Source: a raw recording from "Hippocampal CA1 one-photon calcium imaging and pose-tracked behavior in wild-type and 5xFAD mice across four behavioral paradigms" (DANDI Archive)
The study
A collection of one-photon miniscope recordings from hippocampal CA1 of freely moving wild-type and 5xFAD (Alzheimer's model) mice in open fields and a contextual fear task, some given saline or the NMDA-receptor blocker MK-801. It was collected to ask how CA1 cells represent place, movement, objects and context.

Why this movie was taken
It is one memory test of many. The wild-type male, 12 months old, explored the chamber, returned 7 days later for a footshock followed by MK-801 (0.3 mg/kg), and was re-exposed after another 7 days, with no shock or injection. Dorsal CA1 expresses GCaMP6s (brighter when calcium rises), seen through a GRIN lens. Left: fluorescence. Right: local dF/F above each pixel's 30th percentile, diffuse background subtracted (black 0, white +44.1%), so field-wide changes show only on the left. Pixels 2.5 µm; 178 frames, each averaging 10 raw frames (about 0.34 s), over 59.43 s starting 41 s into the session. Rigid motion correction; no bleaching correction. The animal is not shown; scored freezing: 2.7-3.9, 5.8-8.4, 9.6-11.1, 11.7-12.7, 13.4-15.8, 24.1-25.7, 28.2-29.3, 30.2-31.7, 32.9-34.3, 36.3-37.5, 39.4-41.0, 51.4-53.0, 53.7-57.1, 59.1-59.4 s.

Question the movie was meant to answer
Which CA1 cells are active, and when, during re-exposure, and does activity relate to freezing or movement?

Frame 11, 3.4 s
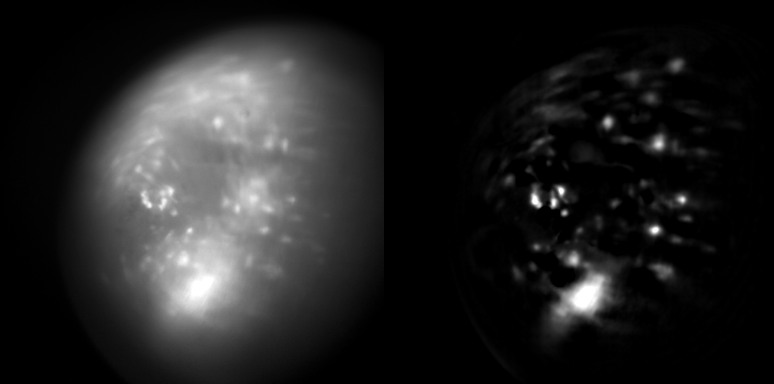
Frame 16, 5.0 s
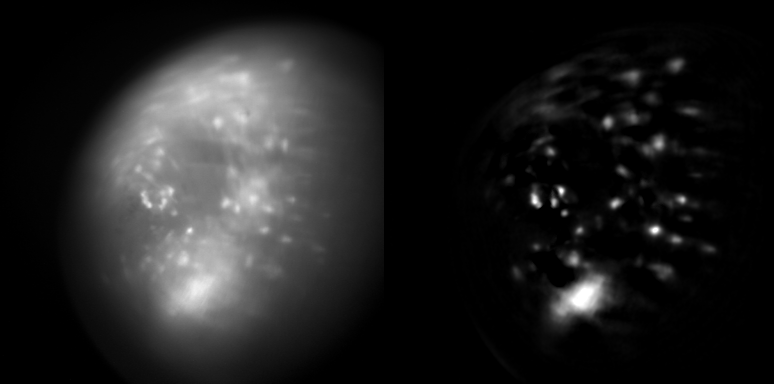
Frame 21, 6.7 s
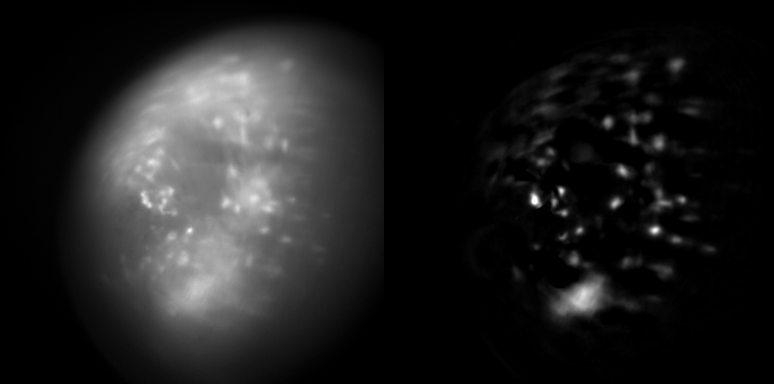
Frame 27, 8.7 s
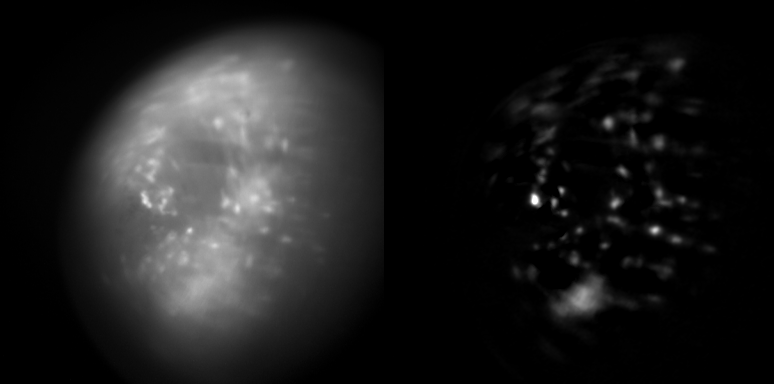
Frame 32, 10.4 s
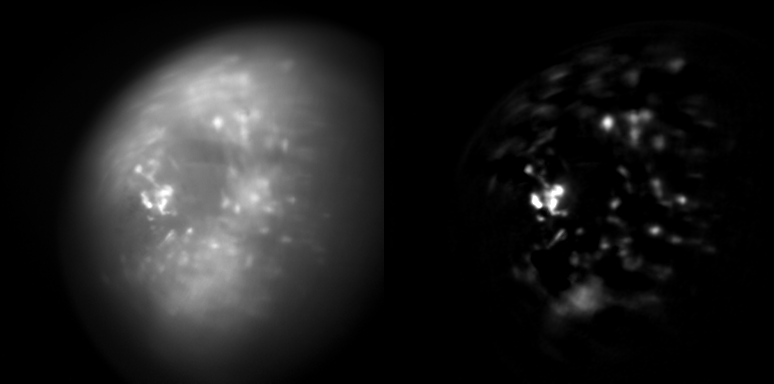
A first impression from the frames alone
A recurring optical state, seen as a disc plus a lens-edge arc, often overlaps freezing and may track posture. The disc appears around 3.4, 5.4-6.7, 18.5, 23.5-25.2, 30.6, 44.0-45.3 and 51.0-53.1 s. A faint arc at the lens margin seems to accompany it in several of these frames (6.7, 18.5, 23.5-25.2, 30.6, 52.4 s), so one shift of brain, lens or focus probably causes both. Most episodes overlap a bout, and three begin about 0.4-0.6 s before the scored onset (5.8, 24.1, 51.4 s). The episodes at 18.5 and 44 s do not overlap freezing. A posture adopted at freezing may move the tissue, which would add false synchrony exactly where behaviour is being tested.

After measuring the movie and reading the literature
Sliding dirt shadows in a miniscope mimic activity
A disc and an arc that switch on and off in this brain movie are patches uncovered when two dark shadows jump sideways over still tissue, most likely dirt moving inside the head-mounted microscope and not brain activity.

What moves here is a pair of shadows; why they move was not tested. Head orientation, uncorrected shift traces and the scope's identity, which would name the cause, are not available.

The disc and the arc are real and belong to one event. The disc jumps between two levels, usually within one or two frames, in nine runs; the arc switches with it (r = 0.82). Both are in the raw fluorescence, about 5% in size, so background subtraction did not make them. Averaging ten raw frames can only blur the switch, and rigid correction could shift a fixed shadow by no more than 3.2 px.

In 12 of 12 transitions each bright half has a darkening half to its right. A dark bar slides right and uncovers tissue at its left end: the disc. A dark circle slides right and uncovers a crescent: the arc. Raw frames show the bar's end retreating. Fits give about 28 px for the bar and 16 px for the circle. Tissue moves 0.05 px or less on average and at most 0.54 px in any one transition, with no consistent change of sharpness or brightness. So the first reader is right that one cause produces both, but the data speak against brain, lens or focus movement as that cause.

A second mouse points to the instrument. In F26, one of five other movies, the circle's dipole recurs at the same image position, and two windows not used to find it agree (r = 0.49, p = 0.003; r = 0.29, p = 0.013; right sign in 18 of 20 steps each). I infer a shared scope with movable dirt. Evidence against a single dirty part: the bar is absent in F26, the two jumps differ, and F26 switches less cleanly. F53 has a marginal match in one window (p = 0.023, uncorrected), F12 and F20 none that is significant. The lens rim shifts 0.41 px, so a slight jolt of the scope may take part. The same mouse's open-field film shows no match, but it is cropped and compressed.

A special link to freezing is not established: the shadow is ON in 40% of freezing and 20% of other frames (p = 0.08), four of nine onsets shortly precede a bout (p = 0.10), and F26 shows nothing (p = 0.90). What holds is that switches avoid stillness: all 14 bouts are wholly ON (five) or wholly OFF (nine), against 9.4 expected, unmatched in 166 shifts, and switches favour high-motion bins (rho = 0.54, p = 0.033). Movement flips the shadow and stillness leaves it.

The record does not mention this. The nearest paper opened, Minian (PMC9205633), removes static background and tissue motion; its passages do not describe moving shadows. This is a quality-control warning for this session, not biology.

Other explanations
1. Brain, GRIN-lens or focus shift (first reader). For: lens-rim residual 0.41 px, so a slight whole-scope jolt may accompany a switch; head pose and raw shifts untestable. Against: tissue mean shift at most 0.05 px, no consistent sharpness change, shadows move 16-28 px. ~8%.
2. Processing: background subtraction, motion correction, averaging. Background subtraction cannot be the cause, since the disc is in the left panel. Rigid correction could move a fixed dust shadow by at most 3.2 px. Averaging 10 raw frames blurs the switch time but cannot make plateaus. Sole cause ~2%.
3. Light leak or reflection. For: circle halves are unequal. Against: 12 of 12 transitions have a darkening half and global brightness does not change consistently. ~3%.
4. Neural or vascular signal. Against: square plateaus, sub-second falls (fast for GCaMP6s, established knowledge), straight-edged shadow, circle recurs in another mouse. ~2%.
5. Loose dirt on the implanted lens top. Fits the bar, which is unique to F34; does not fit the circle seen in F26. Open for the bar.
6. A special link to freezing. P(ON|freeze) 0.40 against 0.20, p = 0.08; 4 of 9 onsets lead a bout by 0-0.8 s, p = 0.10. Nine of 14 bouts are wholly OFF. F26: none, p = 0.90. Not established. What is seen is that switches avoid freezing: 14 of 14 bouts are all-ON or all-OFF (circular-shift mean 9.4, none of 166 shifts reached 14). Switches are commoner in high-motion bins (rho 0.54; circular p = 0.033), ON time is not (rho 0.12).

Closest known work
Nearest opened: PMC9205633 (Minian; keyword passages). Same: treats non-neural optical structure in one-photon miniscope movies (vignetting, granular noise, background, rigid motion). Differs: the passages do not describe moving shadows, and subtracting a minimum projection removes only static structure. What is left as new is only this instance in this dataset.
PMC5871355 (CNMF-E; opened): no match for dust, dirt or artifact.
PMC9490007 (miniscope review; opened): lists filters and dichroic as parts; no dust or loose-filter passage returned.
PMC12068630 (GRIN implantation; opened): no such passage.
PMC11992088 (CaliAli; opened): motion and session-joining artefacts, not moving shadows.
PMC7308847 (slide-scanner shading correction; not opened, opening): dust leaves intensity artefacts; static, no animal.
That dust casts shadows in microscopes is general knowledge.

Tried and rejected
- Shift estimates of cell regions against the disc: |r| at most 0.16. The dark-patch window itself gave dy r = -0.57, which is the moving shadow misread as shift.
- Autocorrelation minima (45 and 42 px) reflect feature size, so were not used as displacements; fits used instead, and they differ between bar and circle.
- Circle-window template match alone is not sufficient: F20 reached 0.79 there, above its own null of 0.67, with nothing in held-out windows. The F26 claim rests on held-out windows and the step picture. F26's own first step component matched the template only weakly (r 0.33).
- The main movie's tissue control window is not clean (r 0.50), because it shares transition frames with the template.
- F26 frames viewed directly did not show the circle clearly; it needs step averaging, and F26 changes are less cleanly two-level.
- Open-field template search gave scattered locations.
- The switch-motion p of 0.002 assumed independent bins; the circular test gives 0.033.
- One script returned nothing and was rerun in parts.

